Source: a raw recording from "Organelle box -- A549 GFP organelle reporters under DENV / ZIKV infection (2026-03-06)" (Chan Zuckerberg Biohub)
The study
Live A549 human lung adenocarcinoma cells, each well carrying one GFP-tagged organelle marker, were imaged every 6 h with Dengue virus, with Zika virus, or uninfected (two wells). With this marker there are 9 Dengue fields (well C3), 9 Zika fields (D3) and 17 control fields (A3, B3). Fields of one well may overlap and are not independent replicates.

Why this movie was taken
It is one field of the Dengue well, part of a systematic collection; nobody chose it for what it shows, and it may be uneventful. Left: GFP-tagged VPS35, a marker for retromer / endosomes, as a maximum projection that may not span the cells' whole depth (gamma 0.7; the brightest parts can saturate). Right: label-free phase reconstructed from brightfield, one plane. Spinning-disk confocal, 0.353 µm per pixel. Only 4 frames, at 0, 6, 12 and 18 h after the first; filming began a few hours after virus was added, exact delay and dose not given. No channel reports which cells are infected. Cells can move, divide or detach unseen between frames. Bleaching, drift and focus are not corrected.

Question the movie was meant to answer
Do the VPS35 signal and the cells' appearance change over 18 h in a Dengue-exposed well, and how does this compare with the Zika and uninfected wells?

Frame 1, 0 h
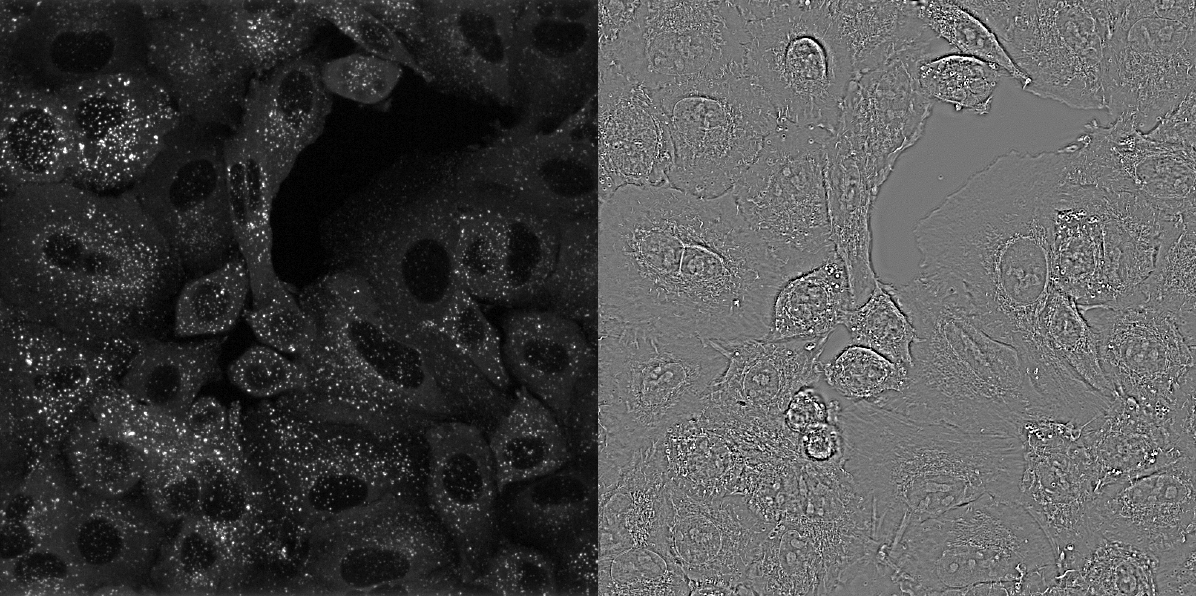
These A549 cells form a nearly confluent epithelial sheet, and VPS35-GFP reports how each cell sorts its endosomal cargo. VPS35 is the core of retromer, which from other work is known to cycle between the cytosol and endosomes, recruited by Rab7 and SNX3. There it rescues receptors from lysosomal degradation, returning them to the Golgi or plasma membrane. Dengue virus enters through endosomes and replicates on ER membranes, so the experiment asks whether infection disturbs this sorting compartment. Infected cells are not marked, and entry may already have occurred.

At this point retromer appears to be at work in most cells: VPS35 sits on many discrete puncta over a fainter cytosolic pool, while nuclei exclude the diffuse signal. Puncta lying over nuclei probably belong to endosomes above or below them, merged by the projection. Cells differ strongly: two neighbours carry especially bright, coarse puncta while others are dim, which could reflect uneven expression, cell depth or endosome state, and cannot be assigned to virus.

Most cells are spread and attached. A large cell extends a thin lamella into a cell-free gap, and some cells appear binucleate. Two small, rounded, phase-contrasted bodies may be dying cells or recently divided daughters; one frame cannot decide.

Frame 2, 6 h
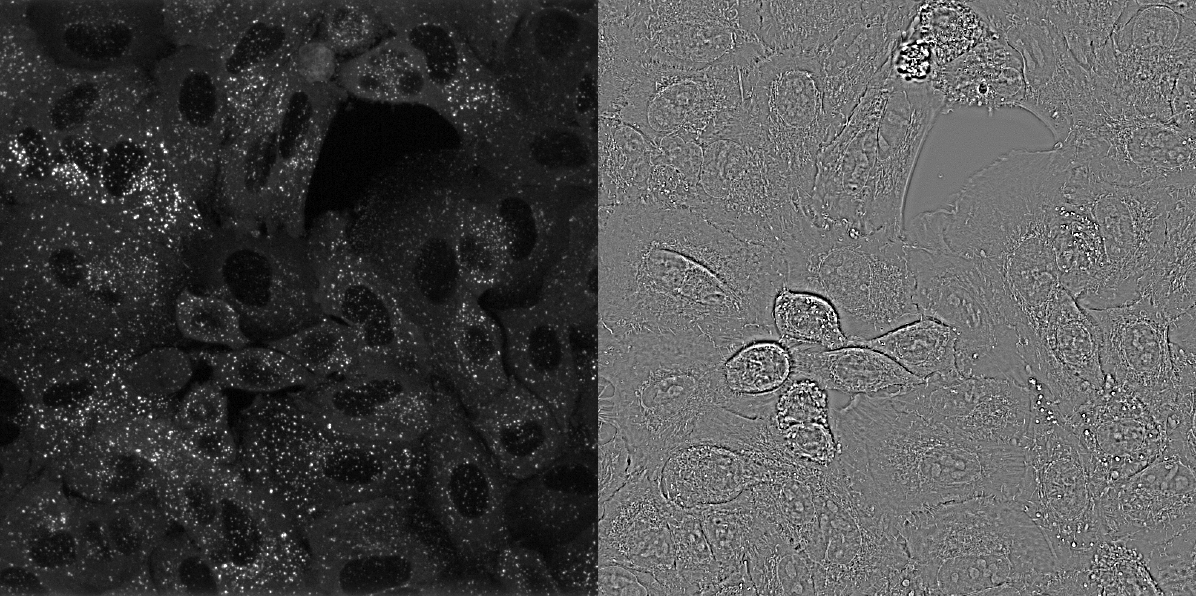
The sheet is closing its gap, and retromer stays on endosomes. The border cells have broadened and the lamella still faces the opening, leaving much less bare substrate. Cell spreading and migration probably did this, as in other epithelial sheets closing free edges.

VPS35 remains punctate in most cells, with no general dispersal into the cytosol. The brightest, coarsest puncta, earlier scattered around two nuclei, now lie largely to one side of several nuclei. If these are the same cells, their endosomes may have moved along microtubules as the cells changed shape; virus cannot be assigned.

Beside the gap, a dark, granular rounded body has diffuse VPS35 and no clear nucleus, probably a dying cell. A smooth, rounded cell in the central cluster also has mostly diffuse VPS35 without a nuclear void, perhaps because its nuclear envelope broke down for mitosis. The earlier rounded pair appears larger and less compact with VPS35 puncta, favouring live cells if they are the same ones.

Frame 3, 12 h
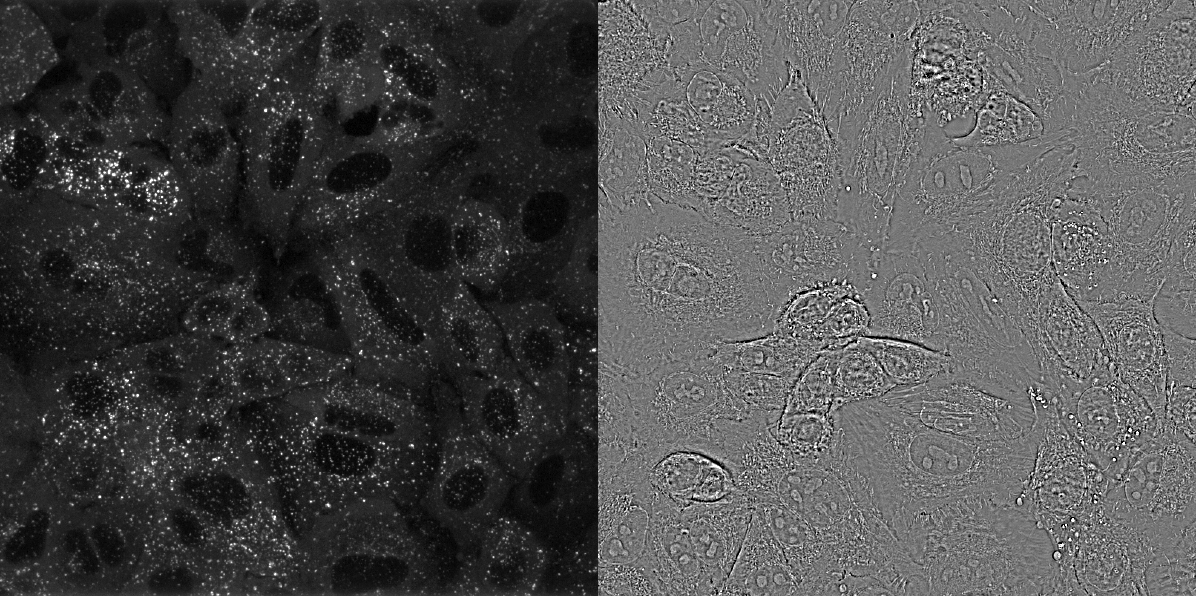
The sheet has almost sealed its opening: spread cells with oval nuclei now occupy the former bare area, leaving a residual hole. Bare area in the field is about 280 µm², a tenth of that at the start. Migration and spreading probably account for this, perhaps helped by division.

Two cells may have divided unseen. Where the smooth, rounded cell with diffuse VPS35 lay, flatter cytoplasm now contains two small nuclei and VPS35 puncta. This supports the mitosis reading, with retromer back on endosomes, though migration could have replaced the cell. Above it, the dim cell's large oval nucleus has given way to two curved nuclei, perhaps new daughters, with fine puncta in the hollow of at least one.

Near the brightest group, another nucleus is now hollowed on one side around a rounded, coarse-textured patch of cytoplasm. Such patches may be organelles gathered around the centrosome and Golgi; Dengue is also known to concentrate ER into perinuclear replication compartments (PMC10754076), but nothing here marks ER or virus.

The brightest cells have drawn their coarse puncta into tighter clusters beside the nuclei. Cell contraction could concentrate endosomes this way; swelling or fusion is unresolved. Elsewhere VPS35 remains punctate. By the residual hole, a thick granular region with mostly diffuse VPS35 lies close to where the compact granular body was; whether it is the same cell is unknown.

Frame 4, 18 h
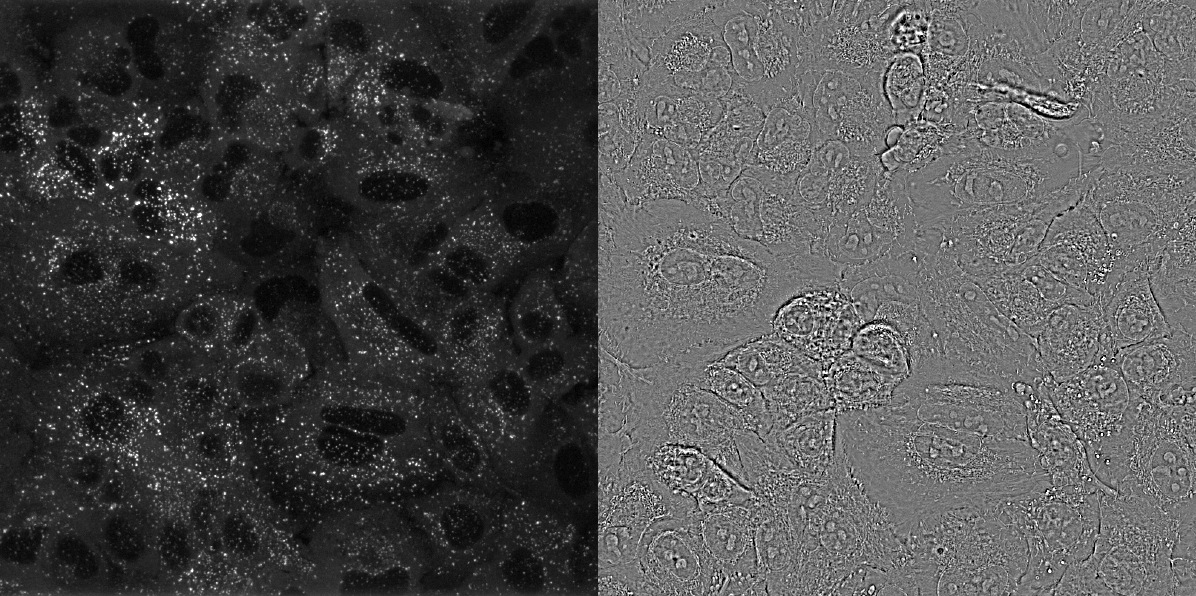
The sheet is now crowded, and retromer still sits on endosomes 18 h into filming: VPS35 puncta hold about 17% of the signal, as at every earlier time. Smaller nuclei crowd the upper sheet and the residual hole has closed, probably through division plus migration.

In several of these crowded cells the nucleus is now hollowed or kidney-shaped, facing a rounded, coarse-textured zone of cytoplasm roughly 12–20 µm across; some zones hold few VPS35 puncta. Organelles packed around the centrosome in crowded or recently divided cells could do this. So could the perinuclear ER compartments in which Dengue replicates (PMC10754076); without an ER or viral marker these cannot be separated.

The brightest cells have loosened their endosome clusters, and coarse VPS35 puncta spread among several nuclei. This favours reversible contraction over lasting collapse, though new daughters could have shared the puncta. Not every close pair of voids is two nuclei: in phase, one pair is a single indented nucleus. The large pale cell beneath them remains binucleate.

Near the upper edge, the thick granular region has been replaced by small rounded, blebbed bodies, with a narrow, refractile strip of mostly diffuse VPS35 nearby. Beside the strip a small, very dim, smooth patch has appeared where cells lay before, so a cell there probably retracted or died. Virus cannot be assigned as the cause.

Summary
Retromer, with VPS35 at its core, is known to cycle between cytosol and endosomes, returning receptors to the Golgi or plasma membrane before lysosomes degrade them. Most of these A549 cells keep VPS35 on discrete puncta over a fainter cytosolic pool from 0 to 18 h, and the share of signal in puncta stays at 17–18%, so endosomal recruitment persists while the sheet reorganises. Bare substrate falls from about 2,800 µm² at 0 h to 1,300 at 6 h and 280 at 12 h; the opening is closed at 18 h, probably by migration helped by division. More, smaller nuclei crowd the upper sheet by then.

Endosome position changes more than punctate recruitment. In the brightest group, coarse puncta surround two nuclei at 0 h, lie to one side of several nuclei at 6 h, form tighter clusters at 12 h and spread out again at 18 h. From 12 h, and in several cells at 18 h, nuclei are hollowed around a coarse-textured zone of cytoplasm. A rounded cell with mostly diffuse VPS35 at 6 h was probably mitotic. A granular body at 6 h, and blebbed bodies with a retracted strip at 18 h, suggest a few deaths.

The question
Partly. VPS35 stays punctate in this Dengue-exposed field, and the same measurement stays nearly flat in a second Dengue field (19–20%), one Zika field (17–19%) and three uninfected fields (12–18%, each rising by no more than 2.5 points from 0 to 18 h). These samples therefore show no Dengue-specific loss of retromer from endosomes. Mean cell signal rises about 7% here, changes by −1% in the other Dengue field and +5% in the Zika field, and falls 5–7% in the uninfected ones; differences this small between single wells cannot be assigned to virus. Gaps also shrink in the uninfected fields, so closure is ordinary sheet behaviour. The hollowed nuclei with granular zones are the one candidate change in appearance. The second Dengue field has some too, but an uninfected field also has a curved nucleus with gathered puncta, and the uninfected fields opened are much sparser. Infected cells are unmarked, filming began after virus addition, and most fields of each well were not compared.

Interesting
1. By 18 h several nuclei are kidney-shaped around a coarse-textured zone roughly 12–20 µm across, some with few VPS35 puncta. Dengue concentrates ER into perinuclear replication compartments of similar size (PMC10754076), and in other cells its protease activity is seen from about 8 h after infection (PMC9640912), so the timing fits; crowding or recent division could also gather organelles there. Confidence is fairly high for the shapes, low for virus. Stain ER and viral NS3 or dsRNA in the same cells, with density-matched uninfected fields.

2. A rounded cell at 6 h has mostly diffuse VPS35 and no nuclear void, its punctate share less than half that of the same place at 0 or 12 h; by 12 h its place holds two small nuclei and puncta. Retromer might leave endosomes in mitosis and return afterwards, although rounding could blur puncta in projection. Confidence is low to moderate. Image z-stacks through division with a chromatin marker and an independent endosome marker.

3. Bright, coarse VPS35 puncta persist in one neighbourhood while its nuclei apparently multiply by 18 h, though some paired voids are lobes of one nucleus. Daughters may inherit a high reporter level or an enlarged endosome state. Confidence is moderate for persistence, low for inheritance. Track lineages every few minutes and compare GFP with total VPS35 and EEA1 or Rab7 staining.

